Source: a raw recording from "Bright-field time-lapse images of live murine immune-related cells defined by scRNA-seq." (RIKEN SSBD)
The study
The depositors filmed single live mouse cells in bright field, then isolated each with an automated cell picker and profiled it by single-cell RNA sequencing, which gave its type. One set covers three cell lines (T cell, leukemia, hematopoietic progenitor); another covers primary blood CD4+ T, CD8+ T and B cells.

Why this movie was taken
It is one of many recordings in a collection pairing label-free movies with sequencing-defined cell types, and was not chosen for a particular event. It shows one cell typed as leukemia line, imaged in a mixture of the three lines (mixture inferred from the file name). No treatment or control is recorded; medium, temperature and substrate are unknown. Nikon Ti2-E, 20x objective, one focal plane, greyscale transmitted light; there is no reporter, and brightness depends on optical contrast and focus. 30 frames, 1 min apart, 0 to 29 min. The field is a 32 x 32 µm crop, enlarged 4x (0.08 µm per pixel as shown), with fixed contrast. The crop appears re-centred on the cell in each frame, so travel across the dish cannot be read.

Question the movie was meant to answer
What do the outline, size and internal bright-field texture of this cell look like over 29 min, and do they change?

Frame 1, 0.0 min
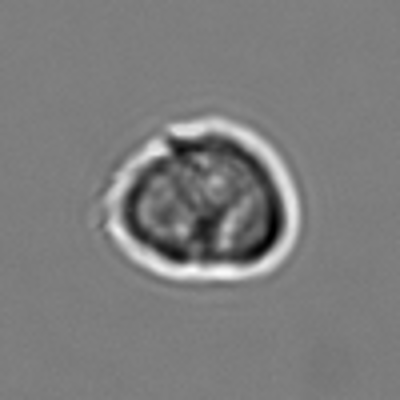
This is a single living mouse leukemia cell, a blood-lineage cell that normally grows in suspension. Such cells have a large nucleus, often with prominent nucleoli, inside a thin shell of cytoplasm packed with mitochondria and vesicles. Beneath the membrane, an actomyosin cortex keeps the cell round through tension, and local changes in that cortex produce ruffles, blebs or indentations within seconds to minutes. The recording asks whether outline, size and texture hold steady over 29 min, before sequencing identifies the type. Contrast comes only from refraction and focus, so no organelle is identified directly.

The cell is now intact and not fully round: it measures roughly 13–15 µm across its long axis, with a continuous, strongly refracting margin suggesting a sealed membrane. Its cortex is uneven, with a sharp step or fold on the upper-left edge, a flattened lower side, and fine, faint projections at the left tip that are probably small ruffles or filopodia. Inside, paler rounded regions are separated by a dark cleft reaching the flattened side, probably a lobed or indented nucleus with organelles in the fold. An early division furrow opposite the step is another possibility; one frame cannot decide, but a furrow should deepen within minutes.

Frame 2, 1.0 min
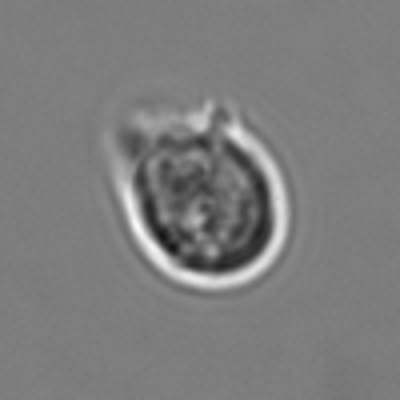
The cell has reorganised its cortex within a minute and now looks polarised. One end is a smooth, evenly curved dome, while the other carries a thin, irregular veil with two small peaks, reaching about 2–3 µm beyond the dense cell body. The veil's faint, broken margin suggests thin cytoplasm without bulky organelles, as expected of an actin-driven ruffle or lamella; in other leukocytes, branched actin can build such folds in tens of seconds. Smooth, round pressure-driven blebs fit this ragged edge less well. The cell may also have rolled, bringing an existing ruffle into view, and one-minute sampling cannot exclude that.

The flattened side has rounded out and the dark cleft is gone, replaced by finer granular texture. This weakens the division-furrow idea, since a furrow should have deepened; a transient fold or a change in the cell's orientation fits better. The dense body keeps its strong continuous margin around the dome, with no sign of swelling or lysis.

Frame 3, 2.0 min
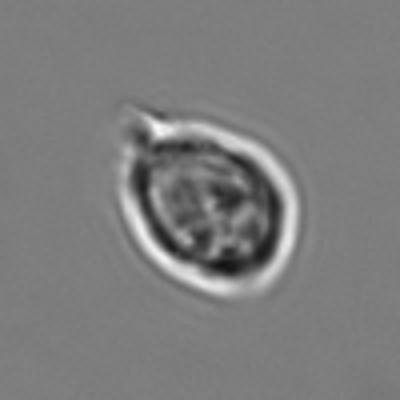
The cell has begun to travel toward its veiled end, and its body now fills most of the space where the veil stood, leaving one narrow, tapered projection about 2–3 µm long near one of the two former peaks. Faint background texture slides back past the cell, so it has moved about 5 µm in two minutes, although passive drift could contribute. The other peak is gone, and a smooth, strongly refracting margin now runs across the formerly ragged end. A thin protrusion followed by advance of the body fits an actin-driven front, as in migrating T cells, which extend a lamellipodium forward and retract a uropod (PMC2808253). The remaining tip points roughly along the path, so it is more likely a remnant of the leading ruffle than a uropod-like tail.

The body is now a compact oval of roughly similar size, slightly angular at the end opposite the tip, so the cortex is still deforming. The internal texture has rearranged, with a dark patch off-centre and coarse granules near that opposite end. Organelles may have moved, but rolling or a focus shift could do the same. No furrow has formed, further weakening the division idea.

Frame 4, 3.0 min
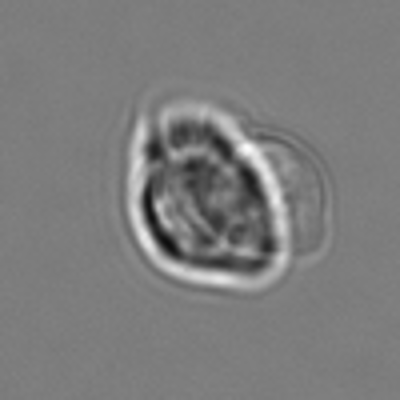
The cell has jumped about 14 µm within a minute, roughly its own length, and it now carries a thin flap on the flank that faces where it came from. Such a step is fast even for a crawling leukocyte, so rolling or fluid drift may have helped. The flap spans about 11 µm of the margin and reaches 3–4 µm outward, with a smooth, curved edge and almost no granules, so the bulky organelles have stayed in the body. Its faint contrast favours a thin sheet, since a thick lobe should refract more strongly. It may be membrane left trailing by the jump, a broad bleb formed when pressure lifts membrane off the cortex, or a flat lamella that happens to face backward.

The body has become angular and straighter beside the flap, while a short rounded lobe now bulges at the old tip, separated from a remaining ridge by a notch. The cortex is therefore remodelling at two sites. The strong body margin remains continuous, and the internal bands have rearranged, probably through deformation or rolling. The notch is shallow and off-centre, with no paired constriction, so it gives little support to division.

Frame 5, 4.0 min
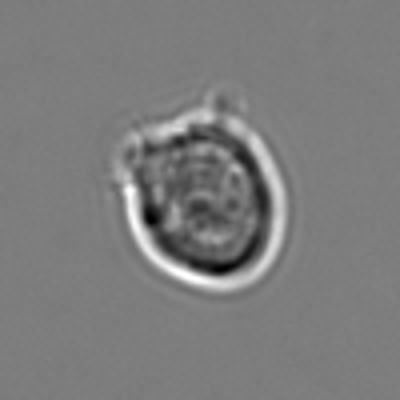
The cell has moved about 7 µm onward within a minute, away from the side that carried the flap, and protrusive activity is now confined to its leading end. The flap is gone and the rear margin is again smooth and strongly refracting. That margin advanced by more than the flap's depth, so the flap was taken in as the whole rear moved up, probably under cortical tension. Steady spreading, which would have favoured a lamella, did not occur; retraction of a bleb or resorption of trailing membrane fits better.

At the leading end, the lobe and notch are gone. An uneven, fairly straight margin now runs between two small, faint projections about 2 µm long, probably ruffles or small blebs. The loss of the notch further weakens the division idea.

The body remains about 13–15 µm across, with no clear swelling. A rounded, finely mottled central region now stands out, probably the nucleus, with dark spots that could be nucleoli, although rolling or refocusing may have revealed it.

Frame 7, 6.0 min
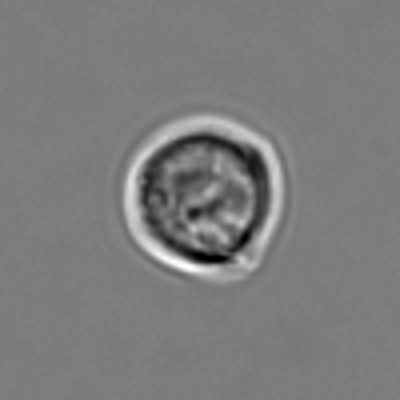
The cell has moved on by about 10 µm in two minutes and rounded up, passing through a brief elongated phase in which both small projections were absorbed. At 5 min it was an angular oval about 16 µm long with only a trace of a projection; by 6 min it is nearly round, at about 12.5–13.5 µm. In the second minute the rear advanced nearly 5 µm and the front only about 3 µm, so cortical actomyosin tension probably drew the rear in faster than the front spread. The modest drop in outline fits rounding or a tilt of the long axis and does not show volume loss.

The cortex is not fully quiet: a small pointed corner, under 2 µm, now juts from the trailing side, opposite the earlier projections, and is more likely a remnant of the tail than a new front. Most protrusions so far have stood on the side facing the direction of travel, which suggests a lasting front–rear axis.

Inside, two ring-like bodies about 2 µm across, possibly vacuoles or nucleoli, appeared at 5 min but cannot be followed to 6 min, when a dark, branched cleft crosses the centre. With no matching outer constriction, this fits a nuclear fold or organelles between lobes better than a furrow, though rolling or refocusing could also expose it.

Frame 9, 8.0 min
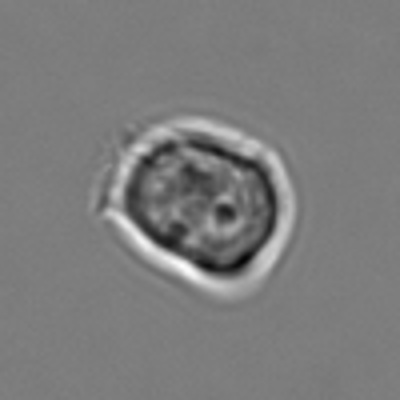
The cell has left its rounded phase and become polarised again, with ruffling gathered once more at its leading end. The pointed corner is gone by 7 min, when about 8 µm of margin on the side away from it breaks into a ragged crest with a faint veil 2–3 µm beyond, while the rest stays smooth. By 8 min the crest has mostly subsided into two thin folds, and the body is an oval of about 12.5 by 15.5 µm, tapering to the veiled end. Ragged, multi-peaked folds favour actin-driven ruffling over a single pressure-driven bleb. The cell advanced only about 4 µm in these two minutes, so ruffling alone does not set its pace. The continuous margin at 8 min argues that the broken edge was ruffled membrane rather than rupture.

Two ring-like bodies reappear at 7 min; at 8 min one is a sharp dark spot in a bright ring, with another dark spot near the slightly indented flank. This recurrence suggests that the 5 min bodies persisted and moved out of focus, as nucleoli or vacuoles would. The central cleft is gone, favouring a transient fold or a different view. The indentation is one-sided, so it gives little support to a furrow.

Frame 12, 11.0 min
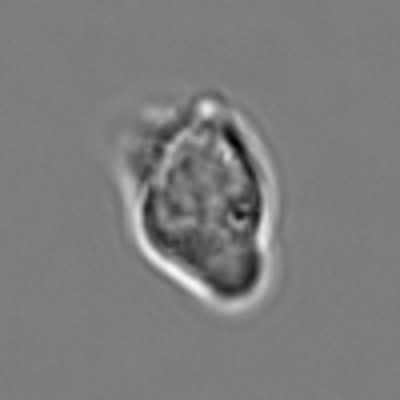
The cell has paused and then surged about 14 µm in two minutes toward its spiked end, stretching along that axis as it goes. At 9 min it had hardly moved, but its leading end drew into a tapered spike about 3 µm long. By 10 min the spike was gone and a thin, smooth cap stood about 2 µm out from the rear. By 11 min a broad lobe about 5 µm wide occupies that rear, with few granules and a strong continuous margin. The rear margin nevertheless advanced about 6 µm in each of those minutes, so the cap and lobe were left trailing and did not push outward over the dish. A uropod-like tail therefore fits better than a forward bleb, although a bleb at the rear is possible.

The leading end again carries a veil, blurred and probably tilted out of focus, plus a small bright bead. The body is about 17 by 11–12 µm, so it has lengthened and narrowed without clear volume change. A notch beside the lobe is one-sided, so it is not a convincing furrow.

One dark, ringed spot persists throughout and ends near the flank. That position slightly favours a vacuole or other vesicle over a nucleolus.

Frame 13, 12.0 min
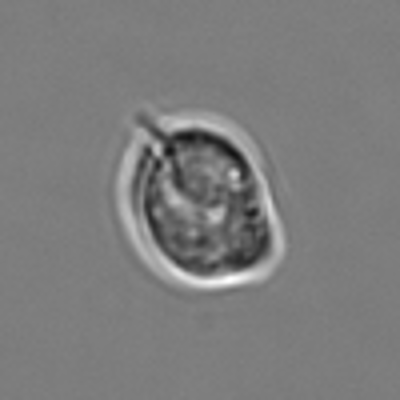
The cell has drawn its trailing lobe up into a compact oval within a minute while continuing forward, its front and rear both advancing about 6 µm. The front was therefore not pulled back; the stretch was lost as the body shortened from about 17 to 14–15 µm and widened. The lobe has shrunk to a blunt corner at the rear, its side notch nearly smoothed out. Fine granules now fill the corner, so organelle-rich cytoplasm has probably moved in as the actomyosin cortex contracted there, consistent with retraction of a tail. Rolling could contribute.

The blurred veil has given way to a stiff-looking, narrow spike about 3 µm long at the leading side, probably the sheet folded edge-on or a filopodium-like process; its position makes a retraction fibre less likely. A thin second contour along the adjacent flank may be the rest of the veil lying against the body.

A dark line runs inward from the spike's base around a rounded region about 6 µm across, suggesting an overlying membrane fold or a nuclear-lobe boundary. It does not cross the cell, and no paired constriction supports division. A dark spot remains near the flank, probably the same vesicle, though its ring is less clear.

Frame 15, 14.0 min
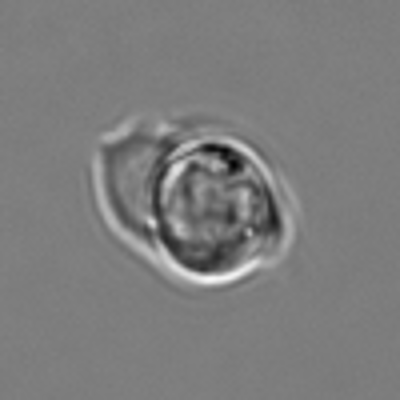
The cell has driven a large, clear lobe out of its leading end, where the spike had stood, making its deepest clear protrusion so far. At 13 min the spike was gone and that margin was merely ragged; a minute later the lobe reaches about 4–5 µm out and joins the body across some 8–10 µm. The whole cell also advanced about 5 µm in that minute. Granules stay behind a sharp, curved boundary, so thin cytoplasm has entered while the bulky organelles were held back. The smooth side fits a pressure-driven bleb, which can inflate within tens of seconds (PMC9337749), with the boundary perhaps its old cortex, but the broken, angular far edge favours an actin-driven sheet; a mixture is possible. Repeated activity here suggests this end is a preferred protrusion site.

The rear corner sharpened at 13 min before shrinking to a thin lip, so the tail did not retract steadily. The dense body is now rounder and smaller, about 11–12 µm, probably because cytoplasm moved into the lobe, though focus contributes. The lobe lacks dense contents, so its narrowed base is not a convincing division furrow. The earlier dark spot cannot be followed reliably.

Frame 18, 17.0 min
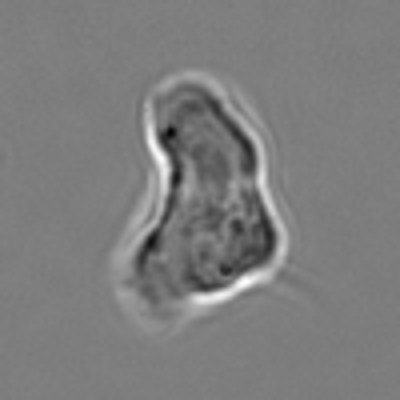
The cell has stretched into its strongest elongation so far, about 20 µm long with a neck roughly 8 µm wide, by pushing its front ahead while the rear almost stayed put. At 15 min the granular body had moved into the area the clear lobe had covered, so that lobe was filled and not simply withdrawn, while a grainier lobe about 5 µm long opened on a neighbouring side. By 16 min this second lobe had collapsed into ragged folds around a compact oval. Within the next minute the neck advanced about 4–6 µm and the rear only about 1 µm. Actomyosin contraction probably narrowed the waist and pushed cytoplasm forward, as in amoeboid leukocytes. The neck's smoother texture suggests that most granules stayed in the wider rear, while a thin veil spreads from one of the rear corners.

Indentation on both sides raises the division question again, but the neck is wide, open and offset, and formed within a minute; shape change fits better.

A faint fibre trails from the broad end at both 16 and 17 min, behind the advancing neck. With the rear almost stationary, a retraction fibre holding an anchored tail is the likeliest reading, though its attachment is not resolved. The ringed spot near it at 16 min may be the dark spot now seen there.

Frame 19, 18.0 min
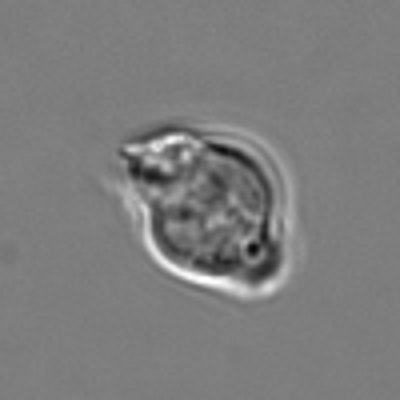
The cell has pulled its rear forward into the space the neck had occupied, ending its strongest elongation within a minute. The rear advanced about 8–10 µm while the leading edge gained another 3–4 µm, so the contents packed up behind the front and the neck was not drawn back. The body is now about 12 µm wide, or about 17 µm along its axis with the pointed tip. Cortical actomyosin probably contracted as the rear lost its grip, the retraction step of amoeboid movement. A division furrow should not open this quickly, so this argues strongly against cytokinesis.

The leading end is now a crumpled crest about 7 µm across, ending in a sharp tip, with a faint veil beside it. This looks like fresh actin ruffling, or surplus membrane and cortex folding up as the neck filled. The crest's reversed contrast suggests that it lies at another height, so tilting may exaggerate the shortening.

At the blunt trailing corner, a dark spot in a bright ring about 2 µm wide is sharply focused, probably the vesicle near the former fibre-bearing corner. That fibre is no longer visible, which fits release of the rear without proving it. The smooth margin elsewhere gives no sign of lysis.

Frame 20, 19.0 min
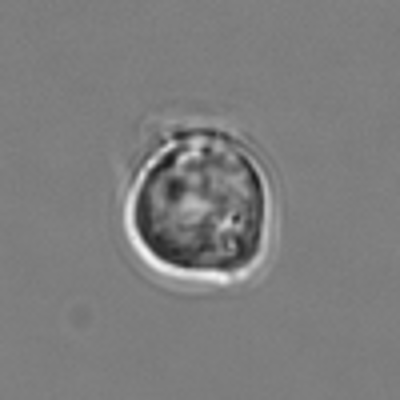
The cell has moved about 8–9 µm onward and rounded up within a minute, reaching about 11.5–12.5 µm across, one of its most compact outlines so far. Its rear advanced about 10 µm and its front only about 6 µm, so the shortening was led from behind: the blunt trailing corner was drawn in while the crumpled crest and sharp tip smoothed out at the front. Contraction of the rear, with tension spread through the whole cortex, would produce this. The smaller outline need not mean lost volume, because a rounding cell gains height, and tilting could add to the effect.

The cell has not gone fully quiet. A faint veil about 7 µm wide still reaches 1–2 µm beyond the leading end near the former crest, probably leftover folded membrane or a new thin ruffle. A small kink on the opposite margin may be the last trace of the blunt corner.

Inside, the sharp ringed spot is gone from that corner. A smaller dark dot and a pale ring-like body now lie deeper nearby, so the vesicle may have moved inward or out of focus, but its identity is uncertain. The neck has left no furrow, further weakening the division idea.

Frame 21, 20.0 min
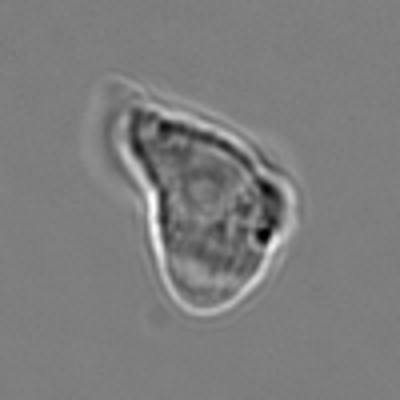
The cell has broken its rounded state and pushed its front out within a minute, stretching into a wedge about 18 µm long and up to 11 µm wide. The front advanced about 9 µm and the rear about 5 µm, so extension outran retraction. A broad veil, about 10 µm along the margin and 3 µm deep, now fans from the narrow leading end. It lies close to the faint veil left after rounding, so that remnant probably marked where actin-driven protrusion resumed, unless the cell rolled. Its thin, granule-free sheet and drawn-out corner fit a lamella or ruffle better than a bleb.

The opposite end is a smooth dome, while a short lobe about 5 µm wide bulges from one flank, perhaps where the cortex yielded to pressure. A dark spot in a bright ring sits at its base, probably the same vesicle carried outward or back into focus.

The interior looks paler and smoother, suggesting a flatter cell, though refocusing could contribute. A central ring about 3 µm across may be a nucleolus. The mild waist is mainly one-sided and gives no support to division.

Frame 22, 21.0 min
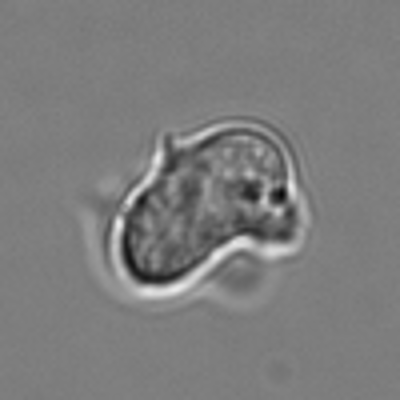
The cell has swung into a kidney shape within a minute while travelling about 10 µm, one of its fastest steps, so that only about a quarter of its outline still overlaps the old one. It shortened from about 18 to 16 µm as its rear was drawn up and its leading end rounded into a broad lobe. Local cortical contraction probably drew in one flank, but the whole cell may also have folded or rolled during so large a move. The vesicle-like dark spot still lies by a short side lobe, yet the order of lobe, dome and veiled end around the margin now looks reversed, as turning over would produce.

The large veil has been lost or hidden. A thin veil now borders the rounded leading end, and a faint rounded flap about 5 µm wide fills the concavity, either a lamella or a shallow bleb at another height. A stubby spike of 1–2 µm marks a fold on the opposite margin.

A second dark body now sits beside the ringed spot, so the cell probably holds more than one vesicle. The central ring is gone, leaving its nucleolar identity unconfirmed. The waist, still about 8 µm wide, fits bending better than cytokinesis.

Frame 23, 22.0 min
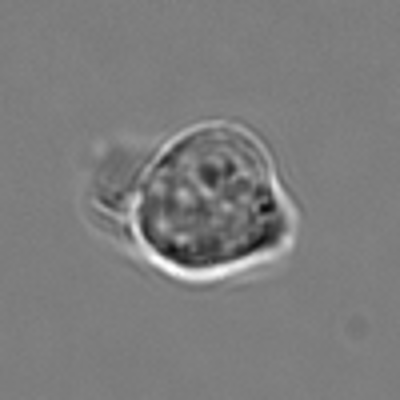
The cell has drawn its rear up toward a broad thin sheet at its leading end, straightening out of its kidney bend into a compact body about 13 µm across. Along the path the rear advanced about 8 µm and the body's front about 5 µm, so the organelle-rich cytoplasm moved toward the sheet and not away from it, probably pressed forward by cortical contraction. The concave flank now bulges smoothly outward, so its indentation was a reversible bend and not a furrow, which counts further against cytokinesis. Tilting could also shorten the outline.

The sheet spans roughly 9–10 µm and reaches 3–4 µm beyond the body, on the side facing travel and close to where the thin veil bordered the rounded end. Bright and dark creases run through it, which suggests a folded actin-rich ruffle better than a smooth bleb. The flap in the former concavity has shrunk to a faint rim, and the spike is gone.

The side lobe persists as a blunt corner toward the rear, with a dark spot at its base, probably the same vesicle. Two other dark bodies now lie deeper; one may be its former neighbour, but refocusing prevents a firm match.

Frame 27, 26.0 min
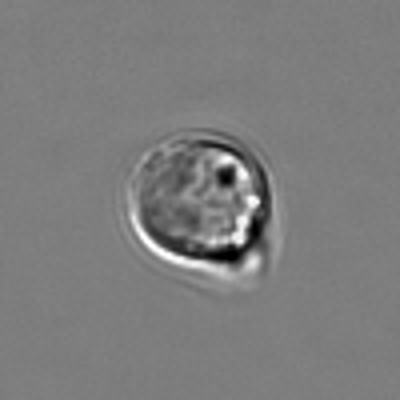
The cell has gone through another cycle of spreading and rounding in four minutes, and its forward travel has now stopped. At 23 min it was an angular wedge about 16 µm long and 13 µm across its base, with thin ruffles along the narrow end. A minute later it had moved about 8 µm on, its body a smooth oval with only a faint veil at the leading end. By 25 min it had stretched to about 15 µm, its front ending in a ragged, squared edge. By 26 min that edge had drawn back about 2–3 µm while the rear stayed nearly in place, so here the front itself gave way. The smooth, closed margin shows that the ragged edge was not lasting rupture; it was probably flattened ruffle, although its straightness could be an imaging effect.

The cell is now nearly round, about 11–11.5 µm across, with a blurred, blunt tail of roughly 2 µm on the side that had been trailing. Cortical actomyosin probably drew most of the protruded cytoplasm back in. A bright, beaded arc inside the tail side is new, probably a folded edge at another height, though clustered granules are possible.

Several dark bodies lined the veiled end at 24 min, supporting multiple vesicles; one separate, larger body probably persists through 26 min.

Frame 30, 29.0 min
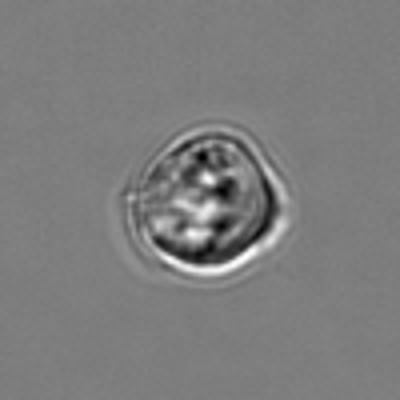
The cell has run one last round of ruffling, stretching and rounding but advanced only about 4 µm in three minutes, so its cortex stays active after rapid travel has ended. The blunt tail gave way at 27 min to a ragged fold with a faint veil on the formerly trailing side. A minute later the cell was a half-dome about 16 by 11 µm, with a crumpled crest at the opposite, leading end, where the margin had pushed out about 5 µm. Two ringed bodies, probably vesicles, kept about 3 µm apart in roughly the same orientation, which favours a new ruffle over simple rolling. A bright arc along the crest supports reading the earlier beaded arc as a folded edge.

By 29 min, cortical contraction has probably drawn the cell into a rounded triangle about 12–13 µm across, leaving a thin veil, a tiny bead and an opposite blunt corner. Coarse internal patches now obscure the vesicles, through rearrangement or refocusing.

Across the recording the cell moved roughly 115 µm along a fairly straight path, with outline and texture changing repeatedly. Its late compact outlines are slightly smaller than the rounded form at 6 min, but the refracting rim also became thinner, so a change of focus or height may explain this and no volume trend can be claimed. No furrow matured, and no swelling or lysis appeared, as expected of a living, amoeboid cell not undergoing cytokinesis.

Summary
This leukemia-line cell behaves as a soft, travelling amoeboid body. The crop follows the cell, but faint background texture and specks slide back past it, showing a net move of about 115 µm in 29 min along a fairly straight path, near 5 µm/min on average. Migrating T cells extend a lamellipodium at the front and retract a uropod at the rear (PMC2808253). Neither actin nor myosin was imaged here, so I infer their roles from shape.

Thin veils, ruffles and lobes stood mostly on the side facing travel, with tails and blunt corners behind. The cell jumped about 14 µm between 2 and 3 min, slowed from 6 to 9 min and surged from 9 to 12 min. At 14 min it extended a broad, granule-poor lobe forward. At 17 min its front reached ahead into a wide neck, about 20 µm long overall, while the rear lagged; by 18 min the rear had caught up, and by 19 min the cell was near-round. It averaged about 7–8 µm/min from 17 to 24 min, then fell below 2 µm/min, although ruffling continued to the end.

Indentations repeatedly opened or smoothed out within minutes, arguing against cytokinesis. The outline stayed intact, with no visible lysis.

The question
The movie answers this partly. It clearly shows the outline changing: a folded oval at 0 min, a ruffled oval at 4 min, a lobed cell at 14 min, a veiled wedge at 20 min and a compact cell at 29 min. Many of these shapes fit steps of extension and rear retraction. Internal texture also changes, but rearrangement, rolling and refocusing cannot be separated.

Projected size fluctuates, with compact bodies about 11–13 µm across and stretched forms up to 20 µm long. Late compact outlines are slightly smaller, but the refracting rim thins too, so one focal plane cannot show whether volume changed. Two other leukemia-line cells also stretched and ruffled; one travelled about 150 µm and the other only about 14 µm net. In a third recording, touching cells became round and quiet. These shapes alone do not identify the cell as leukemia; that requires sequencing and comparison with many cells.

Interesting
1. The cell keeps a front–rear axis through repeated rounding, with most protrusions facing its direction of travel and exceptions at 3, 6, 26 and 27 min. I am confident that it moved, and moderately confident that it crawled. A rounded progenitor-line cell in another recording slid steadily at about 7 µm/min without stretching, so passive drift can reach similar speeds, whereas a T-line cell barely moved. Uncropped tracking beside inert beads, with F-actin and myosin reporters, would separate crawling from drift.

2. A sharp curved boundary holds granules out of the 14 min lobe, and a minute later the granular body has moved into the area the lobe covered. The boundary could be the old cortex behind a bleb, or the edge of a thick body beside a thin lamella. Exclusion is clear, but its cause is uncertain. Fast imaging of membrane and F-actin, with Arp2/3 or myosin inhibition, could separate these.

3. Dark, ringed bodies recur, notably at 8, 18, 20 and 28 min, often but not always toward the rear or flank. They could be vacuoles, lysosomes or lipid droplets; in migrating T cells, endo-lysosomes gather at the uropod (PMC13503823). I am fairly confident that the cell contains discrete bodies, but not of their identity or continuity. Z-stacks with lysosome, lipid and DNA dyes would help.

